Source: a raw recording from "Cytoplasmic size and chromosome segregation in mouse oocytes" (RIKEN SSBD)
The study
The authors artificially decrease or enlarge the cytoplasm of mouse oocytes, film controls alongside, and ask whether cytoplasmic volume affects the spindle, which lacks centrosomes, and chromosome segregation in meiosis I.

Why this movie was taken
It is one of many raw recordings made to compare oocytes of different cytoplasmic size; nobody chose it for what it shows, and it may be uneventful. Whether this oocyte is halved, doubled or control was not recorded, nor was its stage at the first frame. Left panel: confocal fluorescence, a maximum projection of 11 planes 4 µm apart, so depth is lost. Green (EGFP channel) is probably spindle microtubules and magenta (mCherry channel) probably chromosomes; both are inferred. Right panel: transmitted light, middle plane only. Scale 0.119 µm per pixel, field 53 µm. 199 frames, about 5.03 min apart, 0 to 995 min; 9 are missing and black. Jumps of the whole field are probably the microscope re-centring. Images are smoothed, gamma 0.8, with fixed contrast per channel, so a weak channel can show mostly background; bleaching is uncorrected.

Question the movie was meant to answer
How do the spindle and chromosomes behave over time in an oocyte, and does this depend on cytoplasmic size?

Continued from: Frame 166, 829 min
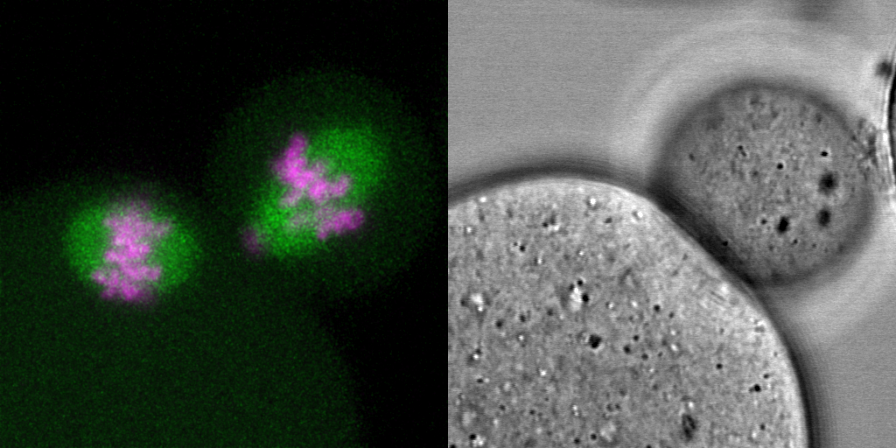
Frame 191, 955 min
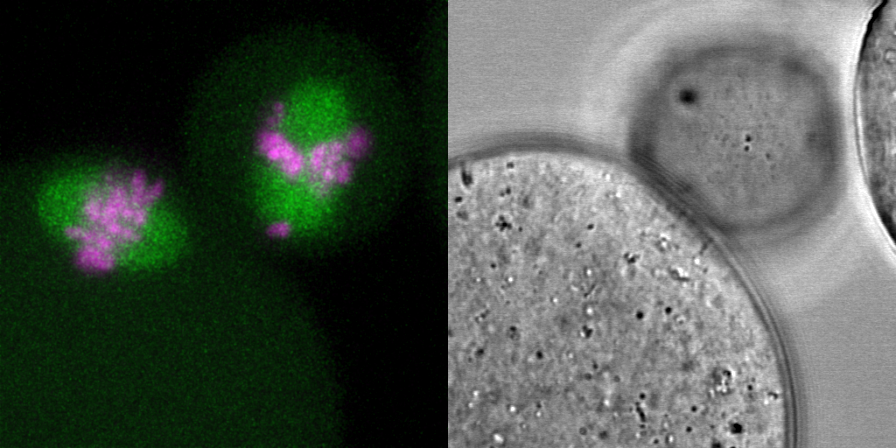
The third oocyte keeps its bipolar spindle without entering anaphase, more than five hours after its first division. Together with a position still about 2–3 µm from the nearest cortex, this supports metaphase II arrest. Its chromosome belt narrows to about 5–7 µm along the axis in side-on views at 840, 875 and 935 min and looks broader between them and at 955 min as the spindle turns oblique. Tilt therefore probably explains the variation, without evidence that congression improved.

The separate sphere's spindle stays about 19–20 µm long but swings roughly 35–40°, mostly by 894 min. The uncongressed body turns with it, always at the same pole and about 9 µm from the belt. This points to a stable polar position, perhaps because it lacks a productive attachment to the opposite pole. Dark granules appear to travel the same way, so rolling of the whole sphere could contribute.

Its belt loosens from 935 min and by 955 min forms two clusters on opposite flanks. They part across the spindle, not toward its poles, so this is not anaphase; a chromosome ring seen obliquely or a disorganized plate could explain it.

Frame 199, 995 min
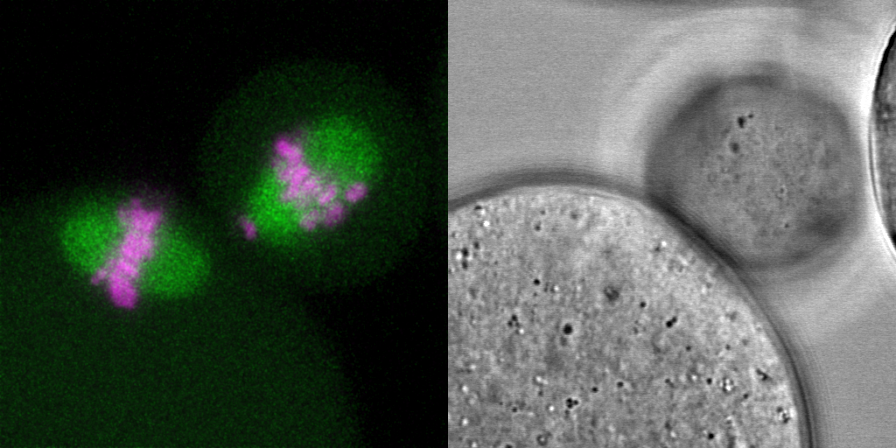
The third oocyte ends the movie in a metaphase II-like arrest. Its dyads again form a compact plate, about 5 µm thick and 12 µm wide, midway along a spindle roughly 19 µm long. One body sits poleward of the belt at 960–970 min and is no longer distinct by 980 min. It may have congressed, but spindle length barely changes and a slight tilt could also widen the belt, so rotation back to side-on remains the simpler reading.

The separate sphere's spindle swings another 30° or so, mostly after 980 min. Its two flank clusters become one continuous, ragged belt, which supports a chromosome ring seen obliquely over a disorganized plate. The uncongressed body turns with the spindle, still about 9 µm from the belt, so it remains associated with that pole, probably without productive attachment to the other.

Neither spindle enters anaphase. With oocyte treatment unrecorded, these behaviours cannot be assigned to cytoplasmic size.

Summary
Mouse oocytes build spindles without centrosomes, probably from organizing centres and chromatin-driven nucleation. The first oocyte lost its germinal vesicle between 5 and 10 min, and microtubules surrounded its chromosomes by 40 min. They grew into an apolar ball carrying about 20 bivalents, then became bipolar between about 161 and 201 min. The spindle repeatedly changed orientation while the bivalents moved from a broad belt (226 min) to a compact equatorial one (427 min). Its gap to the visible cortex fell to 2–3 µm at 448–458 min, reopened, and was 2 µm again at 488 min. Anaphase I began between 488 and 493 min, about eight hours after envelope loss. The midzone narrowed at the polar body boundary to about 3 µm by 553 min and 2 µm by 568 min, and was gone by 588 min, as retained chromosomes loosened within new microtubules without forming a nucleus.

A third oocyte, probably neither earlier neighbour, repeated this transition at about 628–648 min. Its bipolar spindle, clear by 829 min, persisted to 995 min without anaphase, consistent with metaphase II arrest. The first oocyte's polar body left view after about 628 min. A separate sphere that overlapped it, probably another oocyte's polar body, kept a bipolar spindle to the end.

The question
The movie partly answers the behavioural half. It shows ball-to-bipolar conversion (126–226 min), gradual alignment (352–427 min), segregation into two masses (493–513 min) and meiosis II spindle assembly, begun in the first oocyte (578–613 min) and completed in the third (638–829 min). One bivalent lay poleward at 392–412 min but was no longer distinct at 427 min, and no laggard was visible at 513 min. Accurate segregation is nevertheless unproven, because chromosomes overlap in projection and cannot be counted in each set.

It does not answer whether cytoplasmic size matters. Treatment is unrecorded, the cells are cropped and followed for different periods, and differences in timing between them have no known cause. Pooled, size-labelled oocytes are needed.

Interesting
First, a chromosome-bearing sphere about 26 µm across keeps a bipolar, meiosis II-like spindle from about 613 to 995 min. It is probably a polar body whose cytoplasm retains enough tubulin and CDK1 activity, but its extrusion was not seen. The spindle is clear; the sphere's parentage and any arrest are inferred. Tracking it from birth, with CDK1 and EMI2 reporters and then parthenogenetic activation, would test whether it can enter anaphase.

Second, one body in that spindle, probably a dyad, lies near one pole at 638–648 min and again from about 780 to 995 min, ending about 9 µm from the belt. It may lack a productive attachment to the opposite pole. Its position is fairly secure; its identity, its continuity through the pole-on views and its attachment are not. Kinetochore labelling, cold-stable microtubule staining and MAD2 imaging would help.

Third, the meiosis I spindle turns repeatedly (261–488 min), from side-on to nearly pole-on and back, suggesting weak anchoring. The changes in orientation are likely real, but whole-oocyte rolling could cause them. Unprojected stacks with cortical landmarks would separate these, and mild actin inhibition would test the mechanism.

